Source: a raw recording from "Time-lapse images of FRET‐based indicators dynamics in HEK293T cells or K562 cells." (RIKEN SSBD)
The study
Clustered protocadherins are cell-surface adhesion proteins involved in neuronal self-recognition. Two HEK293T populations were transfected separately, mixed, and imaged live 24 h later (Olympus FV1000 confocal, 60x, one plane). One expresses mouse protocadherin γB2 with the FRET donor mTurquoise2 in extracellular domain EC1, the other γB2 with the acceptor Venus in EC5. Both lack the intracellular domain.

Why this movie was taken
It is one of a set of one-minute close-ups of single donor-acceptor contacts, made to compare original with optimized linkers and matched with mismatched protocadherin pairs. This one is a matched pair with original linkers. Both panels show the same 27.6 x 7.2 µm field: top, cyan, donor (405 nm excitation); bottom, yellow, acceptor excited directly at 515 nm, not a FRET channel. 60 frames, about 1.03 s apart, 0 to 61.0 s. Between frames 10 (9.2 s) and 11 (10.3 s), a brief full-power 515 nm pulse was aimed at a 2.8 µm circle, not drawn, about 66% from the left and 48% from the top of each panel, to bleach Venus. In this assay, donor brightening in the bleached spot indicates FRET there. Light smoothing, 3x enlargement (0.046 µm per pixel), fixed contrast per channel; no drift or fading correction.

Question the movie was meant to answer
Does donor signal at the contact change when Venus is bleached locally, and if so, where and how?

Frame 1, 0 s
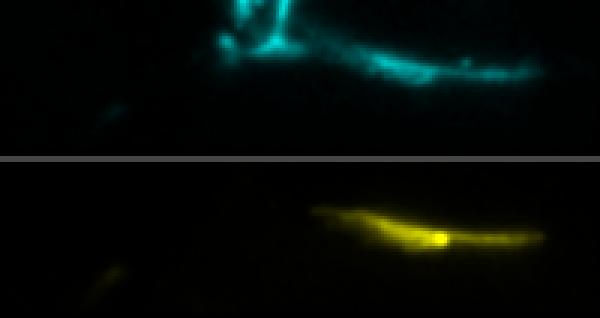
Two HEK293T cells have met and built an adhesive contact from protocadherin γB2. In structural work on clustered protocadherins, matching molecules on opposing cells bind head to tail through EC1-EC4, and cis pairing lets these bonds extend into zipper-like arrays. That antiparallel fit should bring mTurquoise2 on EC1 of one cell close to Venus on EC5 of the other, so Venus can drain the donor's excited-state energy. Both proteins lack the intracellular domain, so the assay mainly reports extracellular binding.

The contact already exists: donor and acceptor share a band about 10 µm long, thick in the middle and tapering into a thin line, as expected if γB2 from both cells has accumulated where they meet. The wide part is probably membrane that is tilted or folded in this optical plane. A faint second patch also carries both proteins. The donor-rich membranes beside the band lack detectable Venus, so they are probably the donor cell's own surface or edges and offer an unpaired reference. One compact Venus focus has no equally bright donor counterpart, perhaps an acceptor-cell fold or vesicle.

Overlap shows proximity only at optical resolution, not FRET. The pulse will remove Venus from the thick part of the band; if the donors there are quenched, they should brighten locally.

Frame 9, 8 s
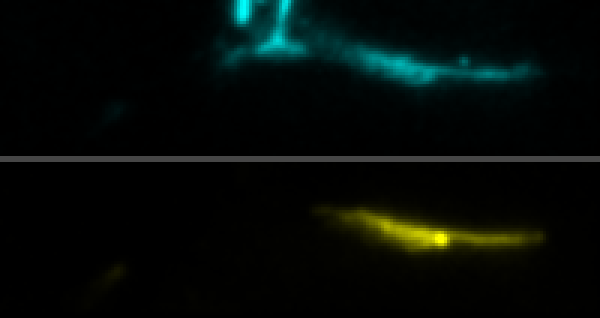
The adhesive contact holds steady before the pulse while the donor cell's unpaired membrane remodels beside it. A compact mTurquoise2-rich spot, at first separate at the outer edge of that membrane, travels about 1.3 µm toward the neighbouring donor-rich strand and joins its end by about 7 s, leaving a fainter strip of donor membrane behind. At roughly 0.2 µm/s, it could be the tip of a small protrusion or retraction fibre being pulled in, or a vesicle; one plane cannot separate these. No Venus accompanies it, so the movement needs no trans partner.

In the contact, both proteins keep the same outline, with only small donor fluctuations in the wide part. That fits a γB2 assembly held in place at this scale, though individual molecules could still exchange. The Venus focus also stays put, making a freely moving vesicle less likely. This stretch supplies the pre-bleach baseline, and the moving spot warns that donor brightness can shift without FRET.

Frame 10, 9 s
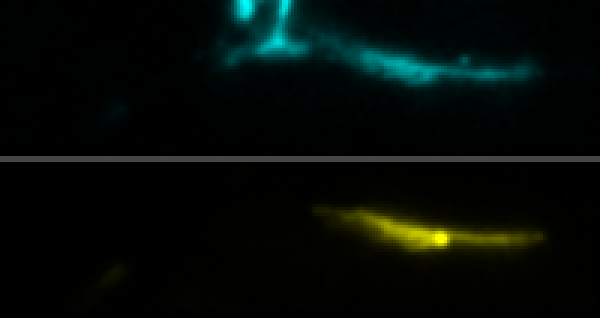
The contact does not visibly change in this last second before the pulse. mTurquoise2 and Venus hold the same outline along the thick part of the band and its thin extension, and the slight differences in donor brightness are no larger than the earlier flicker. The donor cell's unpaired membrane is also quiet: the spot that joined the neighbouring strand has not separated again, and the strand keeps its broadened foot.

The adhesive assembly therefore enters the bleach close to steady state on this timescale, although one-for-one exchange of γB2 molecules would be invisible here. If donors are quenched by Venus across the junction, that quenching is already included in this baseline. The pulse is aimed at the thick part; the compact Venus focus lies just beyond the circle's nominal edge. The thin extension, the faint second patch and the donor-only membrane lie outside too, so they can serve as references for any local donor change.

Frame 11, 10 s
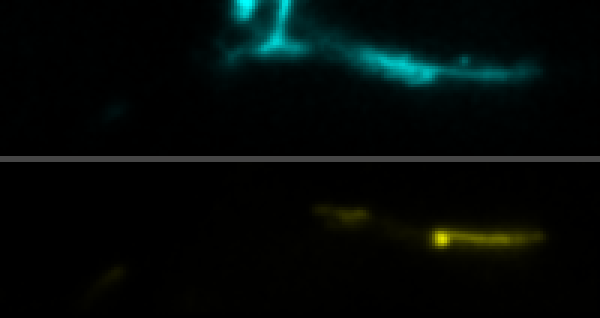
Removing Venus relieves quenching of mTurquoise2 in the adhesive contact, the response expected if FRET links γB2 across the two cells. The pulse destroys over 90% of Venus fluorescence in the core of a 2.7 µm stretch of the thick part, and the donor there brightens by about 16%, well clear of its roughly 1% frame-to-frame variation before the pulse. The thin extension and the donor cell's unpaired membrane show no matching rise, which argues against a general change in focus or illumination. The donor outline also stays put, so the contact has probably lost acceptor fluorescence, not γB2 or adhesion.

Bleaching spills past the nominal circle: the Venus focus and the flank toward the donor strand each lose about a third, while the far extension loses only a few percent.

The donor step is real, but its cause is less certain. Bleached Venus can in some reports yield a cyan-emitting product, and in one study yellow-excitation light alone brightened the older cyan donors CFP and Cerulean by 10-15% (PMC3072413). No donor-only membrane lies within the pulse here to test that.

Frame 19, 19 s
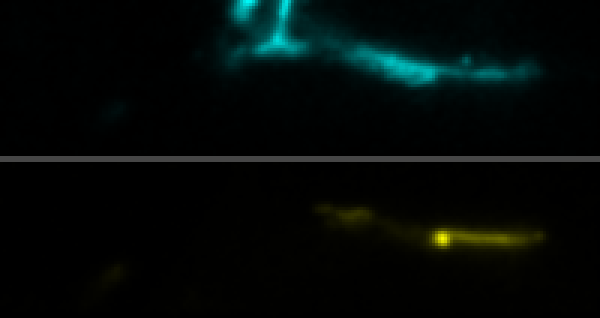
The γB2 assembly keeps most of its molecules in place after the bleach, and the unquenched donors stay bright. mTurquoise2 in the thick part holds about 14% above its pre-pulse level through 19 s, so the gain was not a one-frame fluctuation. That strengthens the FRET reading, although a lasting cyan photoproduct or a lasting light-induced brightening of the donor would also persist.

Venus in the gap climbs from about 7% to 10% of its old level within roughly five seconds and then levels off, while the edge of the donor-strand flank softens slightly. A small mobile pool of acceptor-cell γB2 could do this, or some Venus may be recovering from a short-lived dark state. For comparison, LI-cadherin in HEK293 contacts, which lacks firm cytoplasmic anchorage, diffuses at about 0.12 µm²/s and refills fully within minutes (PMC3478510). An early plateau this low fits γB2 held by trans bonds and cis arrays, though a limited unbleached supply could contribute.

The faint second patch weakens slightly in both channels, probably imaging fade. At the donor cell's free edge, the strand that took in the moving spot dims by about 15%, without Venus.

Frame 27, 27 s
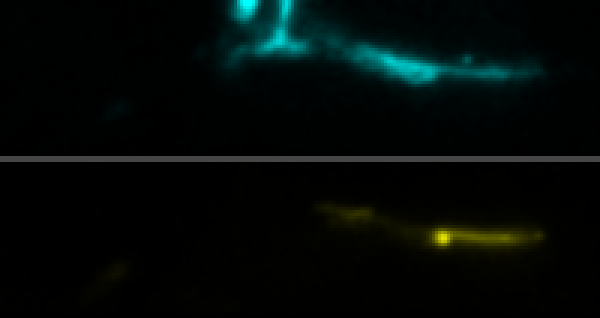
The bleached stretch of contact stays nearly empty of fluorescent Venus 17 s after the pulse, so the acceptor cell's γB2 is exchanging very little across it. The gap has stayed at its plateau of about 10%, while the flanking Venus segment and the thin extension fade slightly without the gap gaining a matching amount. That loss is therefore probably imaging bleaching rather than molecules moving in, and the flat gap fits γB2 largely held by trans bonds and cis arrays.

With few acceptors returning, the donors should remain unquenched, and mTurquoise2 in the thick part does stay about 14% above its pre-pulse level, changing only in fine texture. The thin extension, where Venus survives, shows no such gain and is a few percent dimmer.

The donor cell's unpaired strand, which had dimmed after the pulse, regains most of that brightness here. It carries no Venus and is cut by the edge of the field, so this is probably membrane moving in and out of view rather than FRET. It also shows how much donor signal can vary from membrane motion alone.

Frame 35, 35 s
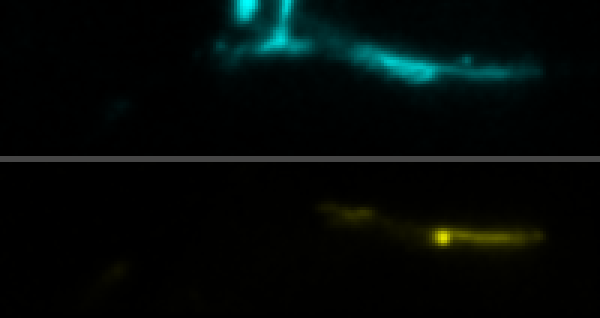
The contact stays in its post-bleach state while the donor cell's free edge goes on remodelling. About 25 s after the pulse, the thick part of the band still has only a trace of Venus, and mTurquoise2 there stays bright within its usual flicker. The surviving Venus beyond the gap keeps its outline, and its focus has not moved. Persistent donor brightness where acceptors have not returned remains consistent with lost FRET, and the poor refilling with γB2 held in the adhesive assembly, but neither point gains new proof here.

At about 34 s, a small mTurquoise2 speck appears at the outer end of the foot of the donor-rich strand, and by 35 s it lies roughly 0.4 µm farther out. It could be a vesicle or the tip of a thin protrusion entering the optical plane. No Venus accompanies it and it lies well outside the bleached circle, so it probably reflects donor-cell membrane traffic or motion, not unquenching.

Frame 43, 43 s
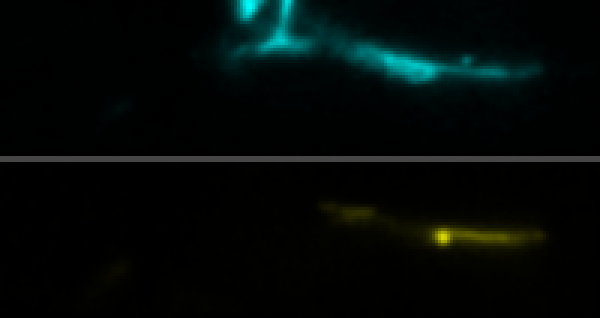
The adhesive contact stays in its post-bleach state: about 33 s after the pulse, the acceptor cell still has only a trace of fluorescent Venus in the bleached stretch. mTurquoise2 in the thick part has not dimmed and remains about 15% above its pre-pulse level, as expected while acceptors are missing. The surviving Venus on both sides fades slightly. It has also shifted by about 0.1 µm since the pulse, together with the donor strand and the isolated second patch, so slow drift is likelier than γB2 sliding within the contact.

The donor cell's free edge provides the only clear event. The speck beside the strand's foot is gone by 36 s, so it was visible for only about two seconds. It probably left the optical plane or merged with nearby membrane, and its brief appearance makes its outward movement uncertain. In contrast, a small donor-only spot beside the thin extension, present since the start, keeps its place relative to the contact, perhaps a membrane fold or tethered vesicle.

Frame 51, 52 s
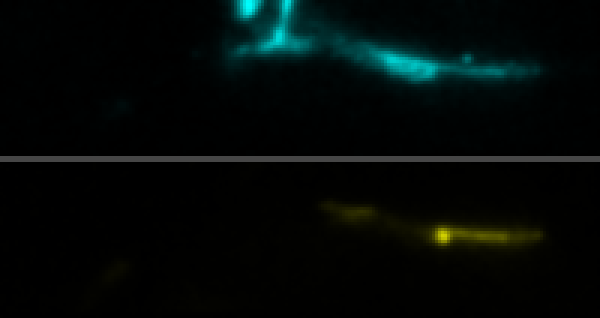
The donor cell's membrane rearranges at one end of the contact while the bleached core stays in its post-bleach state. Between about 46 and 50 s, mTurquoise2 in the shoulder facing the donor-rich strand drops by roughly 15%, to below its pre-pulse level, and stays low, while the adjoining edge of the core becomes slightly brighter. Venus in the same shoulder hardly changes. Renewed quenching would need more acceptor, and imaging fade would not act in a few seconds at one place, so the donor membrane has probably shifted toward the core or tilted out of the optical plane.

In the thick part, mTurquoise2 remains about 15% above its pre-pulse level, and Venus is still only a trace 42 s after the pulse. The surviving Venus and its focus fade without the gap gaining, so imaging loss explains more than exchange. Most of the acceptor cell's γB2 therefore appears immobile over this period, consistent with trans bonds and cis arrays holding it, though a limited unbleached supply remains possible. The donor cell's free edge shows no clear remodelling.

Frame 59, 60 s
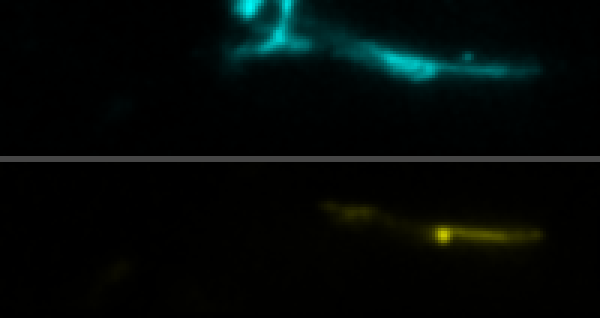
The adhesive contact ends the minute much as the pulse left it: about 50 s later, fluorescent Venus in the bleached stretch is still only a tenth of its starting level. Even allowing for imaging fade, only about 5% of what was lost has come back, so most of the acceptor cell's γB2 still appears held in place. Surviving Venus and its focus have lost brightness but keep their arrangement within the contact.

mTurquoise2 in the thick part shows no late dimming and remains about 14% above its pre-pulse level, as expected if its acceptors have not returned. The shoulder toward the donor strand stays low after its recent rearrangement, and the donor cell's free edge is quiet.

Within the contact, then, donors brightened where Venus was destroyed, at once and without reversal, whereas the free edge changed separately as its membrane moved. Because each cell population carried only one fluorophore, this fits FRET across the junction between matched γB2 molecules. A cyan product of bleached Venus, or direct brightening of the donor by the pulse, remains possible, and one contact cannot show dependence on matching or linker.

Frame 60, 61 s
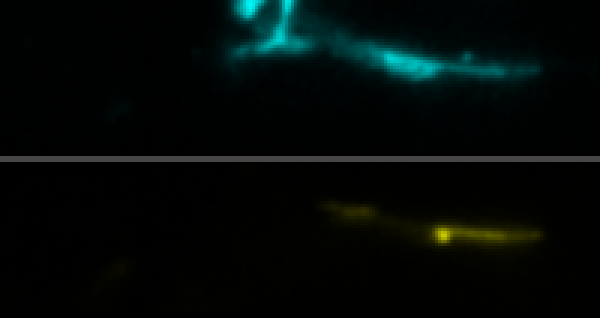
The adhesive contact does not visibly change in this last second. The acceptor cell's bleached stretch still holds only a trace of fluorescent Venus about 51 s after the pulse, while the surviving segments and the compact focus keep their outlines. mTurquoise2 in the thick part remains bright and shifts only in fine texture, within its usual flicker, and the donor cell's free edge is quiet.

The gap has therefore shown no clear refilling since its small early rise, consistent with most γB2 being held in the adhesive assembly, although a limited unbleached supply could also keep it dark.

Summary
Matched γB2 proteins on two HEK293T cells hold an adhesive contact about 11 µm long, where mTurquoise2 and Venus overlap. From 0 to 9 s the contact was steady, while a donor-only spot at the donor cell's free edge moved about 1.3 µm and joined a neighbouring strand by about 7 s. At 10 s the pulse removed over 90% of Venus from the core of a 2.7 µm stretch of the thick part, and mTurquoise2 there brightened by about 16%, as expected if donors were released from FRET quenching. In structural work, antiparallel EC1-EC4 binding would bring the two fluorophores close (PMC5106212). Venus in the gap rose from about 7% to 10% within five seconds and then stayed flat to 61 s. The thick-part donor stayed about 14-15% up with no late dimming, so most γB2 appears held in place. Between about 46 and 50 s the shoulder next to the donor strand lost about 15% of its donor signal, probably by membrane movement. The free-edge strand dimmed after the pulse and recovered by about 31 s, and a speck appeared at 34-35 s. All structures, including the isolated patch, shifted together by about 0.2-0.3 µm, which is mostly slow drift.

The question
Largely answered for this contact. Donor signal rises where Venus is bleached: at once, by about 16% against 1% variation before the pulse, and it lasts to the end. The thin extension, which keeps most of its Venus, shows no gain and fades about 6%. This fits FRET between γB2 on the two cells, with an apparent efficiency of about 13%. Five other matched contacts measured the same way agree: two with original linkers gained about 20-24%, three with optimized linkers about 29-49%, and contact far from the pulse stayed within 2%. The larger gains with optimized linkers favour FRET over a pure light artefact, but cells and expression differ. A cyan product of bleached Venus, or direct donor brightening by the pulse (10-15% for CFP and Cerulean in PMC3072413; mTurquoise2 not tested there), is not excluded. Dependence on matching needs the mismatched pairs.

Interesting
1. Bleached Venus recovers only about 5% of its loss in 51 s, although γB2 lacks its intracellular domain. In HEK293 contacts, γB4 without that domain forms ordered arrays while full-length γB4 does not (PMC11830823), so extracellular trans bonds and cis arrays may be enough to hold it. The contrast is striking: LI-cadherin stays mobile in HEK293 contacts (PMC3478510), and E-cadherin becomes more mobile without its tail (PMC4728362). Poor recovery is clear; the cause is moderately likely, since a limited unbleached supply could also explain it. Test: compare recovery at contacts and free membrane, with trans- or cis-interface mutants and full-length γB2.

2. A compact Venus focus sits where the thick part meets the thin extension, without an equally bright donor spot, throughout the movie. It could be an acceptor-cell fold, a tethered vesicle or an endocytic site. Its persistence is clear; its identity is a guess. Test: z-stacks with membrane and endocytic markers, or surface-only labelling.

3. The donor cell's unpaired membrane remodels within seconds while the core of the contact keeps its shape; only the contact's shoulder rearranges, late. Adhesion may stabilise membrane locally, or the free edge may simply be more active. The contrast is visible; cause is uncertain. Test: image actin and a membrane marker in 3D, comparing matched, mismatched and adhesion-dead pairs.

